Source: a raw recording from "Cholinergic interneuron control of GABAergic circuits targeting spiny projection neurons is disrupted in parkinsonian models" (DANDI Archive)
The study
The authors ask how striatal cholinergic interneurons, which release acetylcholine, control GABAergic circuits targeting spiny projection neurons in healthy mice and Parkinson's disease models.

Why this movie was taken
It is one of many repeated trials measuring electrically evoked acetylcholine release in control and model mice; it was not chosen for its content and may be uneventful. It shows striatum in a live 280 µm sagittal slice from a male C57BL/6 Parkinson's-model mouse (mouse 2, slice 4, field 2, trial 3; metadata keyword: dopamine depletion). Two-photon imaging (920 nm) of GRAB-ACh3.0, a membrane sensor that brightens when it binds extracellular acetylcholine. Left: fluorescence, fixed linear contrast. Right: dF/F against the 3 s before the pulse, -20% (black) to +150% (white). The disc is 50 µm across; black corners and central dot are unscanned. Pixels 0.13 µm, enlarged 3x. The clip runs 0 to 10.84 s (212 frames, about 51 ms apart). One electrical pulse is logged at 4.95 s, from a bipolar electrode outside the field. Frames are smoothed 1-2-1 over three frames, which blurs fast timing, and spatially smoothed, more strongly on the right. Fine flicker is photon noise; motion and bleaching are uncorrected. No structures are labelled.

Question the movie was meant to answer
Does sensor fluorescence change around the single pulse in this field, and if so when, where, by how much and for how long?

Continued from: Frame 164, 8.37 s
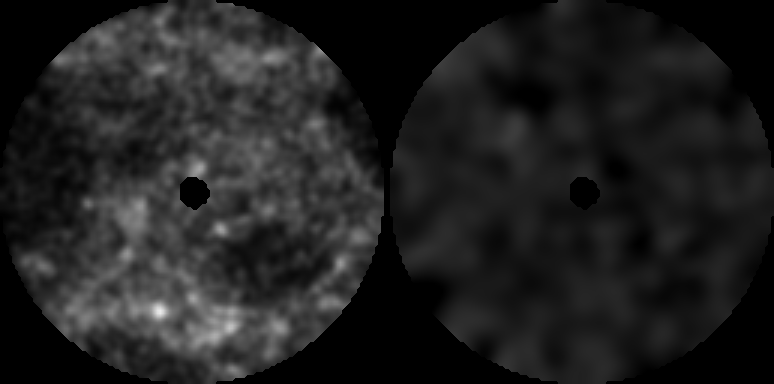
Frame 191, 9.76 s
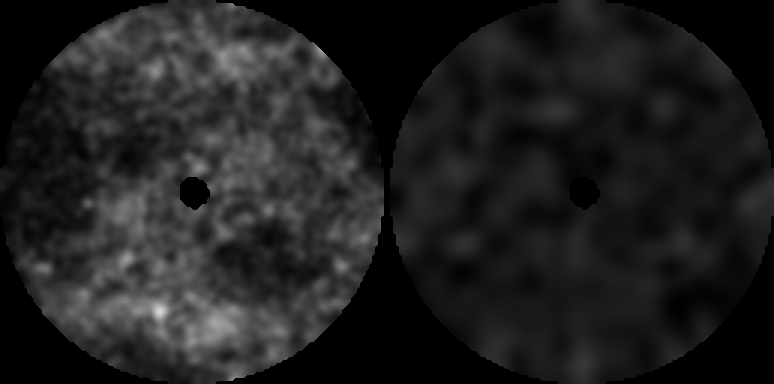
The striatal neuropil stays at rest through about 4.8 s after the pulse, with no second release of acetylcholine and no visible late wave. GRAB-ACh3.0 averages about 4% below reference across the field, only slightly lower than at 8.37 s, so the slow fade that began before the pulse is levelling off. It shows no rebound that would mark the end of an interneuron pause. Bleaching, perhaps with a small focus drift, explains it best, although a lasting small fall in acetylcholine tone cannot be excluded in a single trial.

The local dips, including a cluster of small dark spots up and to one side of the unscanned centre at 9.56 s, change place or vanish by the next sampled moment, as photon noise would. The cell-body-like oval and the bright neuropil spots keep their positions, so the same tissue is still being sampled. Any renewed interneuron firing is therefore too weak or too unsynchronised to resolve here, and the one pulse has left no obvious lasting acetylcholine elevation.

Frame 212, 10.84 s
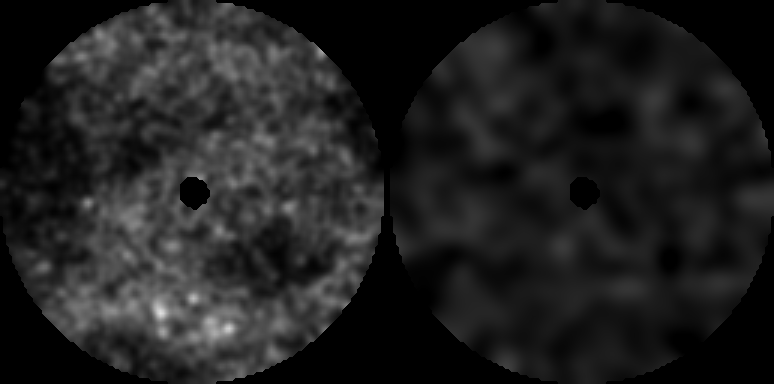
The striatal neuropil stays at rest to the end of the movie, about 5.9 s after the pulse, with no further acetylcholine release resolved. GRAB-ACh3.0 remains about 4 to 5% below reference, on the slow fade that has run since the first frame. Patches become stronger at 10.84 s, but bright and dark ones increase together. The last frame has no following frame to average with, so extra photon noise is likelier than local release.

Across the whole trial, one pulse evoked one acetylcholine transient, shared by most of the neuropil and weak in the cell-body-like oval and, on the map, in the dim edge area. The neuropil average peaked near 70% within about 0.1 s, with areas ranging from about 50 to 95%, halved in roughly 0.3 s and was near reference by about 1 s. Cholinergic axons here can therefore still release strongly together, and acetylcholinesterase and diffusion probably clear the transmitter promptly. Whether dopamine depletion alters either process needs control slices and repeated trials.

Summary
Cholinergic interneurons spread dense, overlapping axons through the striatum. The acetylcholine they release acts on muscarinic and nicotinic receptors until acetylcholinesterase breaks it down. GRAB-ACh3.0 on membranes in this dopamine-depletion-model slice reports the transmitter that reaches them.

Until about 4.8 s the neuropil was at rest, with shifting noise over a slow, even fade, probably bleaching; steady tone would be hidden in the baseline. Around the pulse logged at 4.95 s, the sensor brightened first near the centre (4.88 to 4.93 s) and then across most neuropil (4.98 s), peaking near 5.03 s. The apparent early start and central lead reflect smoothing and scan order: the same lead appears in other fields, including a control. Many axons probably released together, directly excited by the pulse.

The signal then fell across the field, halving by about 5.32 s and nearing reference by 6.01 s, as enzyme and diffusion probably removed transmitter and the sensor unbound. The cell-body-like oval responded weakly; the dim edge area did too on the map, where dim tissue is damped. No second release was resolved through 10.84 s. The sensor ended 4 to 5% below reference, continuing the fade that began before the pulse.

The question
Yes: sensor fluorescence rises once, around the pulse. Allowing for smoothing, the onset falls within the frame being scanned when the pulse was logged. The rise is widespread by 4.98 s and greatest near 5.03 s, when the field averages about 62% above reference and the neuropil about 70% (middle half 55 to 85%). It decays with a time constant near 0.37 s, reaching half in about 0.3 s, about 8% at 5.75 s and 2% at 6.01 s. The rise covers most neuropil, is about 20% in the cell-body-like oval, and in the dim edge area is about 20% on the map but about 35% in the raw fluorescence.

The movie answers clearly whether, when, roughly where and for how long. Exact onset is limited by the 51 ms frames and smoothing. One trial cannot show an effect of dopamine depletion.

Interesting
1. Most neuropil rises and falls together, but not equally. Areas toward one edge and on one side of the centre reach about 80 to 95%, while the opposite side and the brightest resting neuropil reach about 50%. The brightest neuropil gains as much absolute fluorescence as the stronger edge area, so extra unresponsive light or a higher resting tone there could lower its percentage. I am fairly sure of the pattern, less of the cause. Averaging trials, and adding saturating acetylcholine and then a muscarinic antagonist to find each site's range, would test it.

2. The decay follows one exponential, with no clear tail, but halves in about 0.3 s where a control field and another field from this mouse halve in about 0.15 s. The sensor can therefore follow faster, so this decay probably also reflects how long acetylcholine lasts. In other striatal slices acetylcholinesterase inhibition lengthens it [PMC13449880]. Confidence is moderate; the spread within one mouse means this says nothing yet about dopamine depletion. Repeated trials at matched amplitude and partial enzyme block would test it.

3. The sensor fades from about 6% above reference at the start to 4 to 5% below at the end, and similar early fading appears in other fields, including the control. Bleaching is likeliest and a late pause of the interneurons is not needed; confidence is fairly high. Trials without a pulse, and a muscarinic antagonist that blocks the sensor, would show whether any of it is falling acetylcholine tone.

